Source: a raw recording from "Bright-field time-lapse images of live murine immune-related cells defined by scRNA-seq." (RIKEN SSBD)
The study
The depositors filmed single live mouse cells in bright field, then isolated each with an automated cell picker and profiled it by single-cell RNA sequencing, which gave its type. One set covers three cell lines (T cell, leukemia, hematopoietic progenitor), apparently imaged as a mixture (inferred from the file name); the other covers primary blood CD4+ T, CD8+ T and B cells.

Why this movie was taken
It is one of many recordings pairing a cell's appearance over time with its sequenced type, and was not chosen for any event. It shows one cell assigned to the leukemia line. Greyscale transmitted light, one focal plane, 20x objective; there is no fluorescent marker, and brightness is optical contrast that depends on focus. 30 frames, 1 min apart, 0 to 29 min. The field is 32 x 32 µm, enlarged 4x from 100 x 100 pixels (0.08 µm per pixel as shown), so fine detail is limited. The crop appears to be re-centred on the cell in each frame, so travel across the dish cannot be read. No treatment or control is recorded; medium, temperature and substrate are unknown.

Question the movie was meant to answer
What do this cell's outline, size and internal texture look like over 29 min, and do they change?

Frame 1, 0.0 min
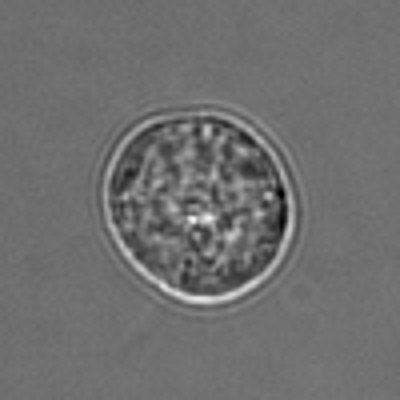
This leukemia-line cell sits rounded and apparently resting, with an intact surface and no sign of division or death. Its shape reflects a balance: an actomyosin cortex under the plasma membrane pulls inward, while osmotic pressure, set by ion pumps and channels, pushes outward. Blood-lineage cells of this kind usually grow in suspension, so with little adhesion to stretch it the cell rounds up. Here the outline is smooth and nearly circular, slightly flattened along parts of its edge, with no bleb, uropod or lamellipodium.

At about 15 µm across, the cell is much larger than a typical resting mouse lymphocyte (roughly 6-8 µm), as expected of a growing, blast-like line. Its interior is coarsely granular throughout, probably a mixture of mitochondria, vesicles and uneven nuclear material. I cannot trace a nuclear envelope. A pair of very bright spots near the centre could be refractile granules or vesicles, or simply structures focusing light in this plane. No aligned chromosome plate or cleavage furrow is evident, so interphase is likely but unproven.

The recording asks whether cortex and volume stay steady over 29 min, and how far the organelles rearrange. At one-minute sampling, blebbing, swelling or furrowing should show, whereas fast vesicle movements will be missed.

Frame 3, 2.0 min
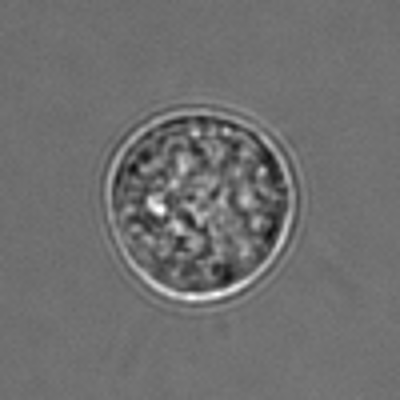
The cell keeps its projected size about constant while its surface evens out and its contents rearrange. The diameter stays near 15 µm, but the flattened stretches of the edge, still angular at 1 min, have given way to an almost perfect circle by 2 min, with its two axes now within about 2% of each other. Cortical actin typically turns over within a few tens of seconds [PMC6080608], so local differences in tension could level out this fast. A loosely held cell rolling to present a rounder profile would look similar.

Inside, the granular pattern is almost wholly replaced each minute, so few structures can be followed. A bright patch lies farther from the centre each minute, by 3-4 µm in two minutes, but with so little of the pattern carried over I cannot be sure it is one granule cluster. Transport, whole-cell rotation or a focus change could all explain it. By 2 min, two very faint thin lines extend several micrometres outward from different parts of the edge, possibly filopodia or tethers to the dish. The surface has formed no bleb or furrow.

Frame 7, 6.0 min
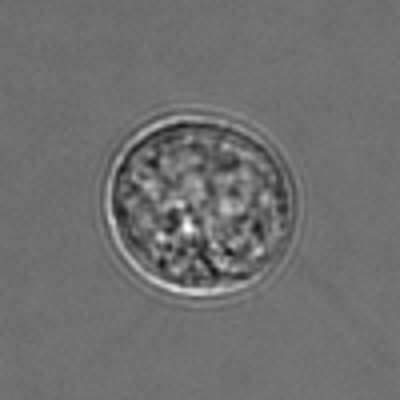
The cortex keeps changing shape, so the near-perfect circle at 2 min was a passing state rather than a settled one. One side flattens at 3 min, the cell bulges into a blunt corner beside it at 4 min, and the edge is rounder again by 5 min. By 6 min the cell is slightly oval, about 15 by 14 µm, with no clear change in projected size. Uneven actomyosin tension probably drives these reversals, although rolling of an irregular cell could contribute. The corner is too broad and shallow to call a bleb.

From 4 to 6 min, coarse granules and the brightest spots lie mainly in one half, while the other half is finer-textured. The nucleus may be displacing organelles to one side, but I see no definite envelope and focus could exaggerate the contrast. The two thin lines outside the cell persist, about a quarter-turn apart. One runs straight outward for roughly 6-8 µm and holds its direction through this interval; the other is clearest at 3-5 min. They are probably out-of-focus filopodia, tethers or retraction fibres, so the cell is perhaps not completely unattached. No furrow has formed.

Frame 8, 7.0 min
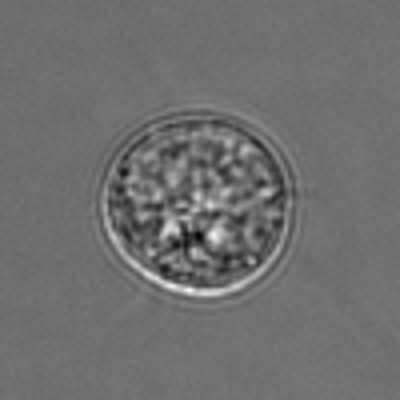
The cell holds its size and slightly oval shape this minute, still about 15 by 14 µm, so cortical tension and pressure look balanced after the earlier bulging and flattening. The contents, by contrast, keep reorganizing. The single brightest spot of 6 min has given way to two bright patches about 4 µm apart, flanking a small dark cluster in the coarse-grained half. Organelles there could have separated or moved through the focal plane; one minute is too long to tell which.

A small bright granule and a dark one near the edge of that half lie within about 1 µm of similar spots at 6 min, but the granular pattern as a whole does not carry over. In so crowded a field such near-matches also arise by chance, so they cannot exclude rotation of the cell. The other half now looks grainier, weakening the idea that a nucleus fills it. The dark cluster is too small and irregular to suggest a chromosome plate. The clearest line outside the cell keeps its direction; if it is attached, the cell has not turned much in the image plane.

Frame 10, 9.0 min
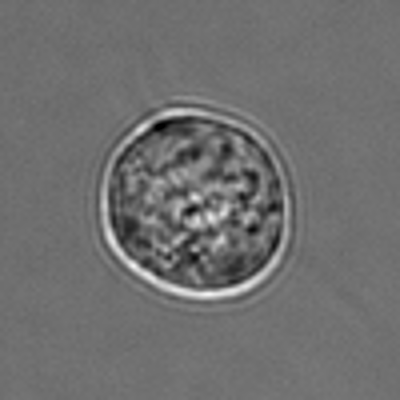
The cell's cortex distorts again. Between 7 and 8 min, one side bulges into a blunt corner with flatter flanks, and the cell lengthens along that axis by about 1 µm. By 9 min the bulge has partly relaxed but persists, with a flat stretch beside it. Like the 4 min corner, this one suggests recurring local imbalances in actomyosin tension. The cytoplasm just beneath it looks smoother and poorer in granules, as if fluid or cortex fills it ahead of organelles. It remains broad and continuous with the body, so I would not call it a bleb. The edge also brightens around the cell, implying a focus or height change, so I would not infer swelling.

The paired bright patches are gone by 8 min, and a new bright-dark cluster lies near the centre at 9 min. A dark spot at the edge keeps its place from 7 to 8 min and a dark patch from 8 to 9 min, but the rest of the pattern does not carry over, so rolling cannot be excluded. The straight line outside the cell still points the same way, which argues against a large turn in the image plane if it is attached. No furrow is visible.

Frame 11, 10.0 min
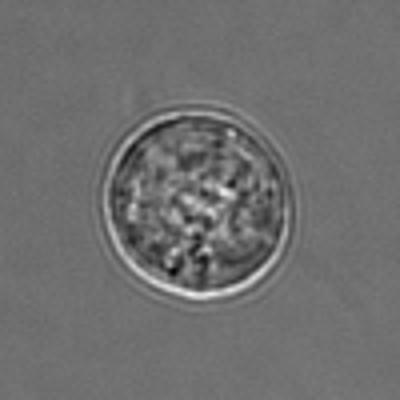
The cortex pulls the corner back in, and the cell is nearly circular again at about 15 µm, with no clear change in projected size. The bulge that peaked around 8 min and was half-relaxed at 9 min is now gone, so it lasted only a couple of minutes, like the 4 min corner. Probably actomyosin contraction restored even tension there. Rolling remains an alternative: a few dark patches lie within roughly 1 µm of earlier ones, but the granular pattern as a whole does not carry over, so they are weak landmarks.

The central bright-dark cluster has broken up into several bright patches, and dark granules now gather close to the edge on the side opposite the former bulge. Organelles may have been redistributed as the cortex relaxed, but the edge is also thinner and dimmer, so a focus shift probably contributes. The straight line outside the cell persists in its old direction, and a shorter one leaves the side near the former bulge. No bleb, furrow or chromosome plate is visible.

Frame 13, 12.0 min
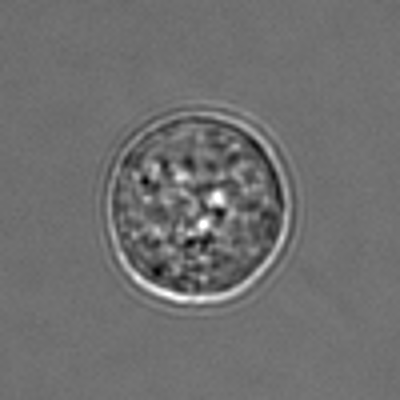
The cell holds its projected size while its cortex makes another small adjustment. It stays about 15 µm long and slightly under that across. By 12 min, one flank of the half that held the dark granules has flattened, making a shallow shoulder beside it. This is milder than the 4 and 8 min corners and again fits local differences in actomyosin tension.

Inside, the contents for once outlast the one-minute turnover. Two bright spots near the centre, about 2 µm apart at 11 min, keep their spacing and shift together by about 1 µm by 12 min, with a dark cluster just beyond them staying near its place since 10 min. The wider granular pattern also carries over, fitting best if the contents turn by roughly 10° and shift by about half a micrometre. These are therefore probably the same organelles, moving together, perhaps as the cell turns slightly. They could be held in a shared region around the centrosome, though nothing here identifies one. Other granules still rearrange, and a dark granule appears near the opposite edge. The straight line outside the cell keeps its direction. There is no bleb or furrow.

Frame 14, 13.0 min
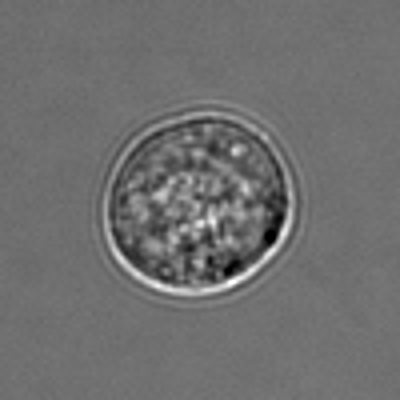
The cell's cortex flattens further along the flank that began to straighten at 12 min, sharpening the shoulder at its end. The opposite side also straightens, so the cell becomes oval between two roughly parallel flanks, about 1 µm longer than wide, while its projected area holds. Uneven actomyosin tension is the probable cause. Rolling cannot be excluded, because little of the 12 min granular pattern carries over.

Two very dark spots, about 4 µm apart, now sit just beneath the flattened flank. They could be granules or vesicles brought there as the cortex deformed, but the edge is also bright and contrasty here, so focus could darken them. The central bright pair has dimmed and no longer keeps its 2 µm spacing, so the organisation seen at 11-12 min did not last. The finer central texture may partly be focus. The straight line outside the cell still leaves the edge beside this flank. There is still no discrete bleb or furrow.

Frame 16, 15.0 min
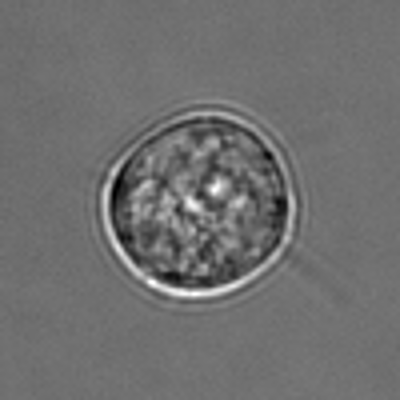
The cortex shifts its deformation to another part of the cell and squeezes it into a clear oval on the way. By 14 min the flank that had flattened by 13 min is rounder, while the opposite one straightens and dips slightly inward near one end, leaving the cell about 1.5 µm longer than wide. By 15 min the dip is gone and the oval has partly relaxed, but the flank remains straight and meets a blunt corner. Projected area hardly changes, so this looks like redistributed actomyosin tension. Some of the granular pattern carries over from 13 to 14 min with only a slight turn, which makes a large roll less likely in that minute; little carries over to 15 min.

The two very dark spots beneath the earlier flattened flank are gone by 14 min, and dark patches lie under the new corner and elsewhere along the edge at 15 min. Such fast turnover makes lasting granule accumulation less likely than an edge effect of focus.

The thin line beside the formerly flattened flank, present in the same direction since the first minutes, becomes darker and clearer from 14 min and runs some 8 µm outward. A tether or retraction fibre could anchor the cell there. There is still no discrete bleb or furrow.

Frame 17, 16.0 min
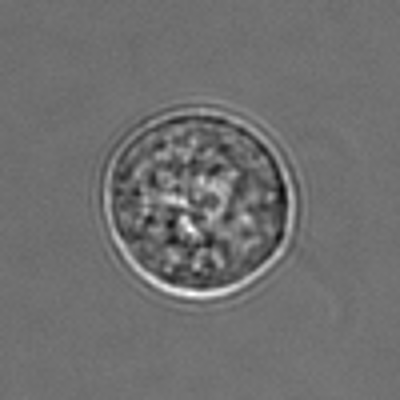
The cortex pulls the newest corner back in, and most of the cell is nearly circular again at about 15 µm, with no clear change in projected size. The straight flank and blunt corner of 15 min have rounded within a minute, so this deformation, like the earlier ones, was brief. Evening-out of actomyosin tension would explain it, although rolling remains possible. One shallow corner outlasts it, on the side where the thin line leaves the cell, with a slightly flat flank beside it. A tether could hold the surface there. The line is now fainter and its far end bends into a hook, with another faint curved line nearby, as a slack, flexible process might look if its outer end had let go; that is only a guess.

The dark patch under the relaxed corner has gone with it, and the edge has dimmed all round, so focus explains the patch better than stored granules. Inside, smaller dark granules are now scattered widely, and two elongated bright patches lie about 2 µm from the previous central pair's places. A bright arc partly encloses a darker centre, possibly a vacuole or chance overlap of granules. There is no bleb or furrow.

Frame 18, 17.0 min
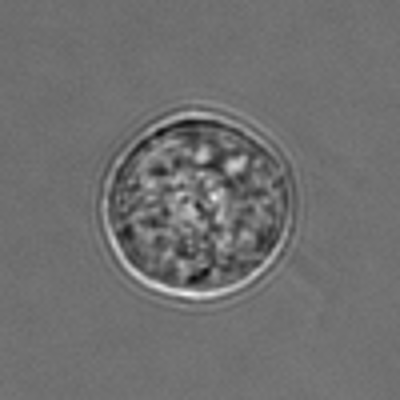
The cortex moves its deformation again at steady volume. The shallow corner beside the faint streak rounds off, while the cell builds a new blunt corner roughly opposite, between two straightened flanks, one ending in a second, weaker shoulder. The cell stays about 15 µm across, so shifting actomyosin tension remains the likeliest cause, with rolling possible. The streak is still faintly present although the corner next to it has relaxed, which weakens my 16 min guess that a tether was holding the surface there.

Inside, both elongated bright patches are gone, and two broader ones lie about 3 µm apart between the centre and the new corner. A short dark arc borders them, with finer texture on its central side. It could be part of a nuclear boundary, but it is too incomplete to trust. The earlier bright arc no longer encloses a dark centre, so a stable vacuole is less likely. A new dark body about 2 µm long lies near the far edge, perhaps a granule cluster or a focus effect. There is no bleb or furrow.

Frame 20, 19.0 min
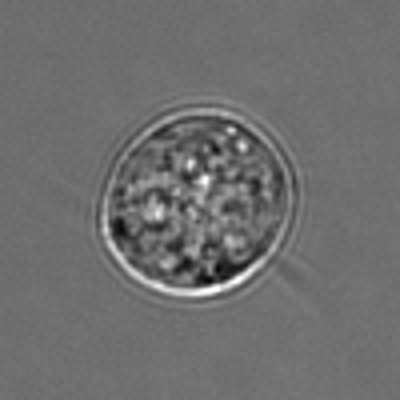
The cortex draws the 17 min corner back in within a minute, then reshapes the cell along a different axis while projected size stays roughly steady. At 18 min the cell is rounder, with two slightly straight stretches. By 19 min it is an oval about 1 µm longer than wide, with nearly parallel flanks. Actomyosin tension redistributing around the cell still fits best, with rolling possible.

One flattened flank now lies next to the thin line, which is at its darkest so far, a paired dark and bright stroke starting at the edge and running about 5 µm outward. It has kept nearly the same direction since the first minutes. A second line shows on roughly the opposite side. Tethers or retraction fibres could hold the cell at these places, and a pull between them might help set the oval, but clearer focus may explain the sharpening.

Dark material appears beneath the flattened flank at 19 min, which could be granules or an edge effect of focus. The possible nuclear arc of 17 min is gone by 18 min, so a nuclear boundary is now less likely. No bleb or furrow is visible.

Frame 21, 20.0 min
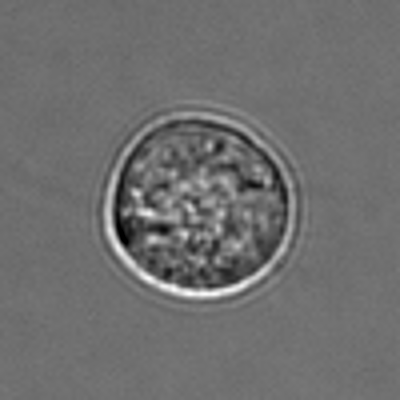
The cortex rounds up most of the oval within a minute while a new flat stretch forms elsewhere, all at steady projected size. The cell is now about 15 µm in both directions, and the flank beside the thin line has become convex again. The flank about a quarter-turn away has straightened, with a very slight inward dip and a weak shoulder at its end. Redistributed actomyosin tension still fits best. A small bright-dark granule pair and a dark patch at the opposite edge stay within about 1 µm of their places, and a little of the wider pattern carries over, so a large roll is somewhat less likely this minute.

The dark material under the relaxed flank has gone with the flattening, while the dark patch at the opposite edge remains and darkens. The larger bright patches have given way to finer texture and short streaks 2-3 µm long, possibly mitochondria or aligned granules.

The long-lasting line beside the relaxed flank has almost vanished, although the edge is contrasty. The line on the opposite side is now clear and runs about 6 µm outward. If these are tethers, one may have let go or left focus while the other holds. No bleb or furrow is visible.

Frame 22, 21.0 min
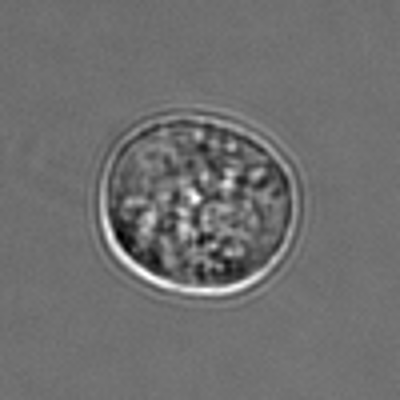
The cortex turns the cell oval again at steady projected size, and this is the strongest elongation so far. It lengthens to nearly 16 µm along one axis and narrows to about 14 µm across the other, so the gain and loss roughly cancel. The flank that straightened by 20 min stays straight, its end shoulder is now clearer, and the opposite flank flattens nearly parallel to it. Uneven actomyosin tension squeezing the cell between these flanks would explain this, although rolling of an irregular cell remains possible.

The dark patch at the edge persists in the place it has held since 19 min and now extends beneath the newly flattened flank, so it did not simply appear with that flattening. Granules there are plausible, though focus could still contribute, because dark lining goes with a bright edge. The short internal streaks have given way to coarse, rounded granules, which weakens the mitochondria reading. The line that became clear at 20 min is still faintly visible near one end of the long axis, so a tether pulling along that axis is possible but unproven. No bleb or furrow is visible.

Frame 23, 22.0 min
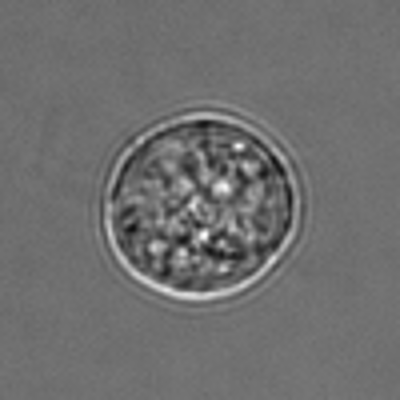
The cortex lets most of the 21 min oval round up and forms a new deformation elsewhere, with no clear change in projected size. The long axis shortens and the short axis widens, each by about half a micrometre, leaving the cell about 15.5 by 15 µm. The formerly flattened flanks are more convex, while a blunt corner appears at one end of the former long axis, beside a newly straightened stretch. Locally shifting actomyosin tension still fits best. A small bright granule near the edge and two bright patches nearer the centre stay within about 1 µm of their places, and the wider pattern carries over weakly with a small turn, so a large roll is less likely.

The broad dark patch under the flattened flank has mostly gone as the edge dims, which weakens my leaning toward granules there and favours focus. A dark band about 3 µm long now lies where separate dark clusters were, off-centre; it is too irregular to call a chromosome plate. Outside the cell, the line near one end of the former long axis persists very faintly, and a curved line now lies just beyond it, perhaps a slack process. There is no bleb or furrow.

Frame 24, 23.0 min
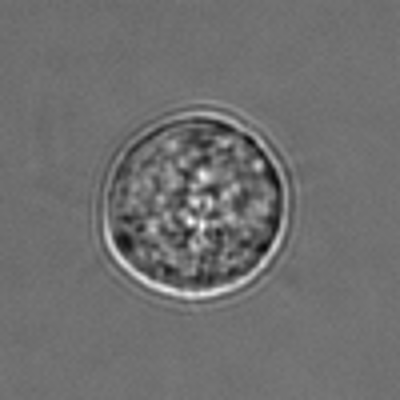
The cortex pulls the 22 min corner back in within a minute and leaves the cell almost round, its axes within about 2% of each other at close to 15 µm. A stretch of edge roughly a quarter-turn from the relaxed corner straightens slightly, with a very slight inward dip at one end. The change in projected width is too small to show volume loss; shifting actomyosin tension still fits best.

Dark material lines the newly straightened edge, which may be focus rather than granules. A dark body about 1.5 µm across on the opposite side lies about 1 µm from a dark spot seen at 22 min, so a granule cluster may persist there. The granular pattern as a whole, however, does not carry over from 22 min, so single near-matches say little about whether the cell has rotated. The dark band has broken into scattered small spots, further weakening any chromosome-plate reading. Faint lines outside the cell now lie on several sides, one of them in the direction of the long-lasting early line, which may have come back into focus. There is no bleb or furrow.

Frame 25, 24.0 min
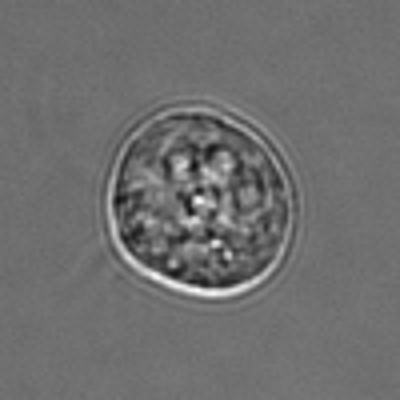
The cortex keeps one flank straight and flattens the edge roughly opposite, turning the nearly round cell into an oval over 1 µm longer than wide, with no clear change in projected area. The flank that began straightening at 23 min is now longer, so this deformation is still developing after a minute, unlike the corners that relaxed within one. Shifting actomyosin tension still fits best. The dark lining beneath that flank has thinned although it remains straight, so flatness does not explain such lining; focus or granule movement must contribute.

Inside, more of the pattern than usual survives the minute, with only a slight turn, so a large roll is unlikely. Within it, several rounded bodies about 2-2.5 µm across, with pale centres and partial dark rims, now stand out. They could be vesicles or vacuoles, or nucleoli if this plane crosses the nucleus, but a focus shift could produce them from existing granules. The dark body seen at 23 min may persist about 1 µm away, smaller and fainter. A thin line now runs about 6 µm outward from one end of the newly flattened edge, probably another tether or retraction fibre. There is no bleb or furrow.

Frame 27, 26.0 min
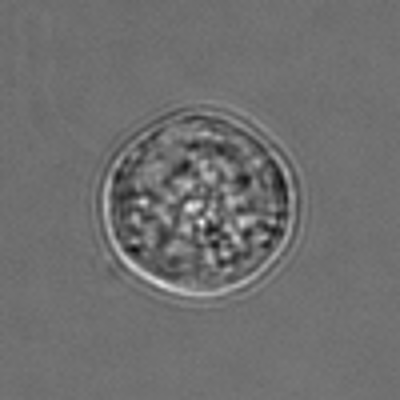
The cortex first continues the squeeze that was developing at 24 min, then redistributes it, at steady projected size. At 25 min the two flattened flanks lie nearly parallel, leaving the cell almost 1.5 µm longer than wide. By 26 min the cell is about 15 µm in both directions. One old flank has become more convex, while a newly straightened stretch meets the other at a broad, blunt corner. The longer-lasting flank was therefore not fixed in place, and shifting actomyosin tension still fits best, with some rolling possible.

The rounded, pale-centred bodies of 24 min give way to fine texture by 25 min and coarser granules by 26 min. The edge dims markedly over the same minute, so a focus change is the better explanation than vacuoles or nucleoli disappearing in place. A bright spot near the centre may persist from 24 to 25 min, possibly one refractile granule or cluster; by 26 min too little of the pattern carries over to follow it. Outside the cell, the line seen at 24 min shortens and fades, while faint curved lines remain several micrometres off another side. There is no bleb or furrow.

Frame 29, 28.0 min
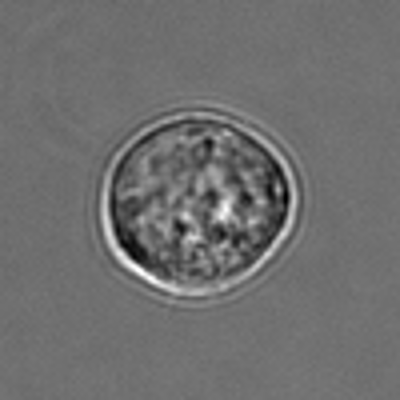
The cortex briefly squeezes the cell along two roughly parallel flanks, then shifts the deformation to one end of the resulting long axis, with no clear change in projected size. By 27 min the 26 min corner has softened and the cell is oval, about 1 µm longer than wide. By 28 min one end of that oval has flattened, with a very slight inward dip, while a straight flank nearby ends in a blunt corner. The cell is still about 15.5 by 14.5 µm, so redistributed actomyosin tension fits best, with some rolling possible.

A dark spot near the flattened edge at 26 min becomes a patch at 27 min and a band at 28 min. Because it precedes the clearest flattening, the flattening cannot be its whole cause; granules may have gathered there, although the edge strengthens all round by 28 min, so focus helps. A bright patch near the centre may persist from 27 min, shifted by about 1 µm. Outside the cell, a thin line now runs in to the edge on one side and curves away at its far end, as a flexible tether or retraction fibre would. There is no bleb or furrow.

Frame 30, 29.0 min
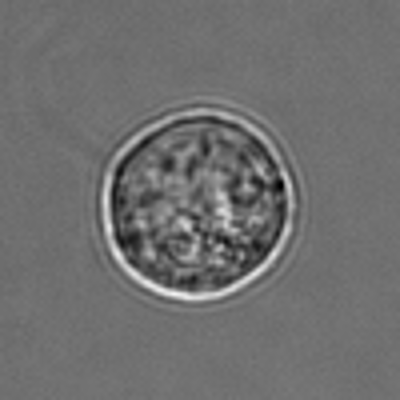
The cortex rounds up the flattened end and relaxes the blunt corner within a minute, while another flank straightens and meets the side at a weak shoulder. The cell is now about 15 µm both ways, with no clear change in projected size. Several landmarks stay within about 1 µm: a dark spot near one edge, two bright patches nearer the centre, and dark material at another edge. Here the wider granular pattern carries over too, better than in any earlier minute and with no turn. Large rotation is therefore unlikely, favouring local actomyosin tension changes.

The dark band shrinks to a patch as its edge rounds, though the edge is at its most contrasty, so some granules may really have moved away. Two dark-rimmed bodies about 2-2.5 µm across could be vesicles or chance overlaps. The thin line seen at 27-28 min still runs in to the edge beside the straightened flank, about 5 µm long, which favours an attached tether or retraction fibre, although one focal plane cannot prove contact.

Over 29 min, the cell kept its projected size near 15 µm while outline and texture repeatedly changed, without visible division, blebbing or death.

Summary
This leukemia-line cell stays rounded because, as known from other animal cells, a contractile actomyosin cortex sets its shape [PMC6080608] against outward osmotic pressure. With little adhesion to spread it, the balance gives a near-sphere. Over 29 min that balance held overall but was repeatedly disturbed locally. The cell evened to an almost perfect circle by 2 min, bulged into a blunt corner at 4 min and again at 8 min, and was nearly circular by 10 min. Flat flanks and corners then appeared at changing sites (13, 15, 17, 22 and 28 min), with ovals at 14, 19, 21, 24–25 and 27 min; the strongest, at 21 min, was about 13% longer than wide. Most corners relaxed within one or two minutes; one flank stayed straight from about 23 to 25 min. Shifting cortical tension is the likeliest cause, but nothing here labels actin or myosin, and rolling could contribute. Thin lines, probably tethers or retraction fibres, extended outward from the cell for most of the recording. No bleb, furrow, chromosome plate or sign of death appeared.

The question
The movie answers partly. Outline and size are clear: the cell stays near-circular and about 15 µm across, its projected area varying by only 1–2% with no trend, and part of that follows focus. One plane shows only projected size, so a modest volume change could escape notice. Texture stays coarsely granular, but its pattern is largely replaced each minute. It clearly survives in only a few intervals (11–12, 23–24 and 28–29 min, more weakly 10–11 and 13–14), with little or no turn of the cell. Elsewhere single granules near their old places are weak evidence, because chance gives many such matches. How much of the turnover is organelle movement, rolling or focus remains unanswered. I never identified a nucleus with confidence.

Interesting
First, this cell is unusually quiet for its line. Three other recorded leukemia-line cells elongate, change outline strongly and put out protrusions, whereas this one only dents and rounds. It might be less adherent, less polarised or at another cell-cycle stage. Animal cells also become spherical on entering mitosis [PMC7423972], but no chromosome plate or furrow appeared, so that is a guess. A DNA dye, or the cell-cycle genes in its own sequencing profile, would test it; myosin II or ROCK inhibition would test whether cortical tension drives the small dents.

Second, one thin line kept nearly the same direction from about 2 to 19 min, and others appeared on different sides until the end, some curved or hooked. Two sibling cells carry similar lines. Rounding cells leave retraction fibres both in mitosis and on losing adhesion [PMC10165398], so this cell is probably not wholly free. Confidence is moderate that the lines are cell processes and low that they restrain its shape. If the early line was attached, the cell did not turn far in the image plane while it lasted. A membrane dye with z-stacks, or a non-adhesive coating, would test this.

Third, dark material sometimes lines the edge, but overall it follows how bright the edge is, not how flat, so focus is the main suspect. A patch that held its place from 19 to 21 min could still be granules. Lysosome and mitochondrial dyes with fast z-stacks would separate these.

